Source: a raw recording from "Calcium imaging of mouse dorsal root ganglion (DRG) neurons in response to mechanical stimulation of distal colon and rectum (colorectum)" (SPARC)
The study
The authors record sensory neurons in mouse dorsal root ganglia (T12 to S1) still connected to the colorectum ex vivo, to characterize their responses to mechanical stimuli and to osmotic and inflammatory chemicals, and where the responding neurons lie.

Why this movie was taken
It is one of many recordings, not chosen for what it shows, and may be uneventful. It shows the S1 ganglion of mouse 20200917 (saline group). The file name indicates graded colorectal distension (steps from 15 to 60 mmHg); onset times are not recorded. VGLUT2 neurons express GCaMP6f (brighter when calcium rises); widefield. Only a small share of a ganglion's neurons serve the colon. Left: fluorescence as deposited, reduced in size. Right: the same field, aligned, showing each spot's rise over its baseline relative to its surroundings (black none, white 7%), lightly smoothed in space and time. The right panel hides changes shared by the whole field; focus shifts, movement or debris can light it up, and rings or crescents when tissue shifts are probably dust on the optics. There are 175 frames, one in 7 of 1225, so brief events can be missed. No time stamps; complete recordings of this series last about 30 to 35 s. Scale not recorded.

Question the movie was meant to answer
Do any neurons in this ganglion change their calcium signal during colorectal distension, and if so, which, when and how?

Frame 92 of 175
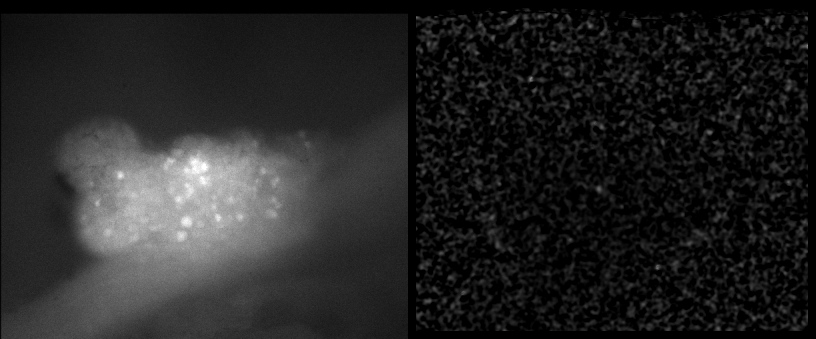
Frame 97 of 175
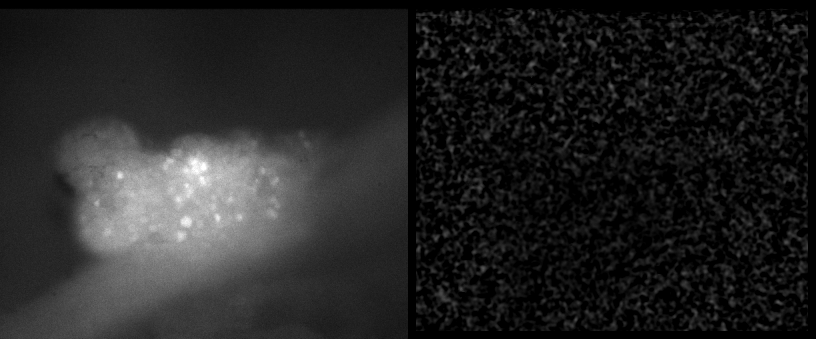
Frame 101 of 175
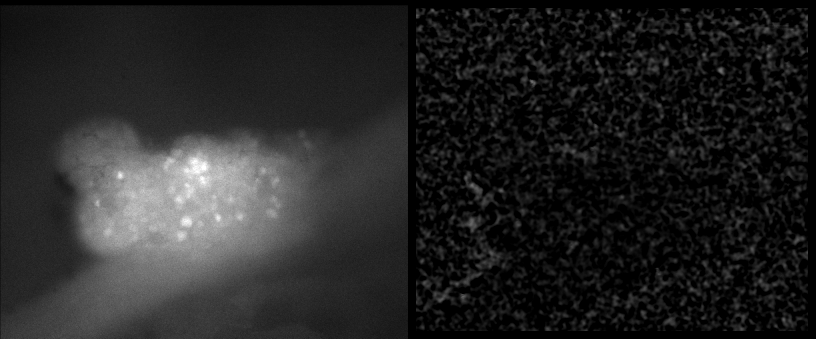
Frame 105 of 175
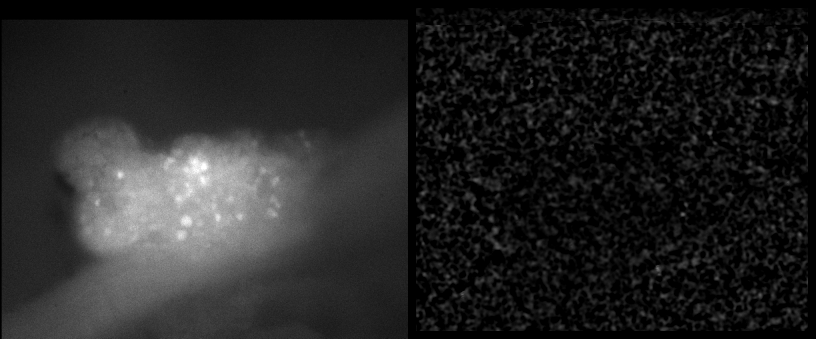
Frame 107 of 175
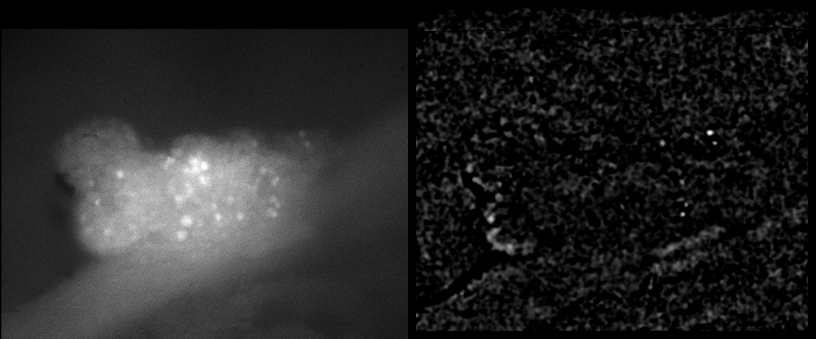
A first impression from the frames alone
A single soma fires briefly late in the third hold, shows nothing in the fourth, then fires for 6-7 s after the last release. Seen: a compact spot of soma size appears at the same cell around frames 87-95. It is absent through the fourth hold, returns at about 134 and lasts to about 168, while neighbouring somata do not follow it. The second episode occurs with the ganglion near rest, so displacement is a poor explanation. Inference: GCaMP6f is reporting repeated spikes. A colonic stretch encoder should fire most at the strongest step, so the candidates are after-discharge, a response to unloading, a cell driven by gut movement after distension, or ongoing spontaneous activity unrelated to the colon.

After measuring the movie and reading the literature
One gut-ganglion neuron active after pressure release
One sensory neuron lit up briefly while the mouse gut was stretched a third time, was not seen to react to the strongest stretch, and then stayed lit for about seven seconds around and after the pressure was let go; the signal is real, but whether the gut caused it is untested.

First, what is missing: no unstimulated recording and no repeated strongest step were available, so a link to distension is untested, and the one possible repeat in the same ganglion is not established.

The ganglion moves in four steps as the colorectum is inflated, which dates the holds to about frames 9-31, 40-64, 73-96 and 106-129. One small spot below the bright upper group changes on its own. After correcting a 4-pixel offset between panels, it is nearly flat through holds 1 and 2, reaches +2.8% late in hold 3, is near zero in hold 4, and stays near +4.8% in frames 134-168. In both episodes, compared with frames in the same posture, it is the largest increase in the ganglion (5.2 and 8.7 SD). After release, sharpness is unrelated to the signal and the spot goes off with the field steady. So 1 cell with 2 episodes is real; repeated spikes are inferred because the group reports decay within 1-2 s.

Measurements against this: without subtraction of early hold 3 the burst is not the highest site; over the whole movie the trace falls as sharpness rises (r=-0.51); one of six neighbours correlates at 0.55. Posture and focus change many structures in hold 4, so silence there is weak evidence. The late onset is fixed only to 129-134.

In Lyr2, after registration, a late rise at the predicted position ranks first in one contrast by a narrow margin but not in two others, and the third-hold burst is absent. The two recordings may even be simultaneous focal planes, though a movement seen in only one argues otherwise.

In other mice, 1 of 3 distension-type movies has a cell whose main rise, +21%, starts about a second after the last release, after a small rise within the hold. In the other two, late cells begin before release. The one shear movie had no site above threshold. Clustering after release is therefore not shown.

The most likely account is irregular excitation, ongoing or from gut movement; muscular afferents are known to respond to contraction. After-discharge is the main rival. Unloading is unlikely: 3 of 4 releases evoke nothing. The nearest papers, PMC6513768 and PMC7991386, class neurons by pressure and shear and describe no such activity in the text I read; figures were unavailable. What remains is one verified small event of unknown cause.

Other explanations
1. After-discharge or delayed response to the strongest step (about 22%). For: in 20201006 S1 one cell rises to +21% from about frame 135, release at 130. Against: that cell already shows about +3% near 131, starting in the hold; the main cell shows no response in hold 4 (measurement compromised); its Lyr2 repeat is not established.
2. Response to unloading (about 7%). For: the main rise starts at or within 5 frames of release. Against: nothing after 3 of 4 releases; late cells in L1 (from about frames 110 and 140, release about 151) and T12 (about 143, release about 147) begin before release.
3. Focus, movement or dust (about 8%). For: whole-movie r=-0.51 with sharpness; one neighbour at r=0.55; hold-4 posture effects. Against: episodes rise and fall at constant posture, map maximum twice.
Separate issue: Lyr1 and Lyr2 could be simultaneous focal planes, which the paper's system allows (about 25%). For: displacement r=0.98. Against: a 3-4 px shift at 164-165 only in Lyr2; frame-to-frame light r=0.07. Lyr2 would then be no repeat at all.

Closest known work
Nearest: PMC6513768 (opened, keyword passages only). Same group, preparation, indicator and pressure steps, 791 afferents in L5-S1, classed by pressure response. Differs: no match for after-discharge, release, deflation or spontaneous. What is left as new is one cell's late time course of unknown cause.
PMC7991386 (opened, most of the text): same method, no post-release activity described.
PMC6288476 (opened, keyword passages): review; muscular afferents respond to contraction, which fits the gut-movement account but not this time course specifically.
PMC3791392 (opened, keyword passages): stretch-evoked calcium in colonic endings with contractions blocked; no post-release firing in the passages read.
PMC13254814 (opened, keyword passages): bladder afferent classes; no after-discharge found.
Discharge that outlasts visceral distension is known in my recollection; I did not find an open paper for it.

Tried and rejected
Traces at the right-panel coordinate without the 4 px offset showed only about 1%; corrected in a check. The first Lyr2 traces followed movement because its left panel is not aligned; redone after registration. A Lyr2 spot at (232,192) gave 7-17% steps that fell to about 2% after alignment: movement. Main-movie sites bright through holds follow posture and were not counted as responders. I dropped my earlier reading that late activity repeats in all three other distension movies: in two of them it begins before release, and T12 and L1 also have cells active at other times.
Processing: the right panel's baseline, smoothing and surround subtraction could sharpen or shift a faint spot, but the episodes are also in the deposited panel without them. Size reduction and widefield blur may mix overlapping cells. Keeping 1 frame in 7 cannot create a 7 s event but prevents spike counts and exact onset. Late-activity comparison used threshold-picked sites and approximate hold times, without matched controls.

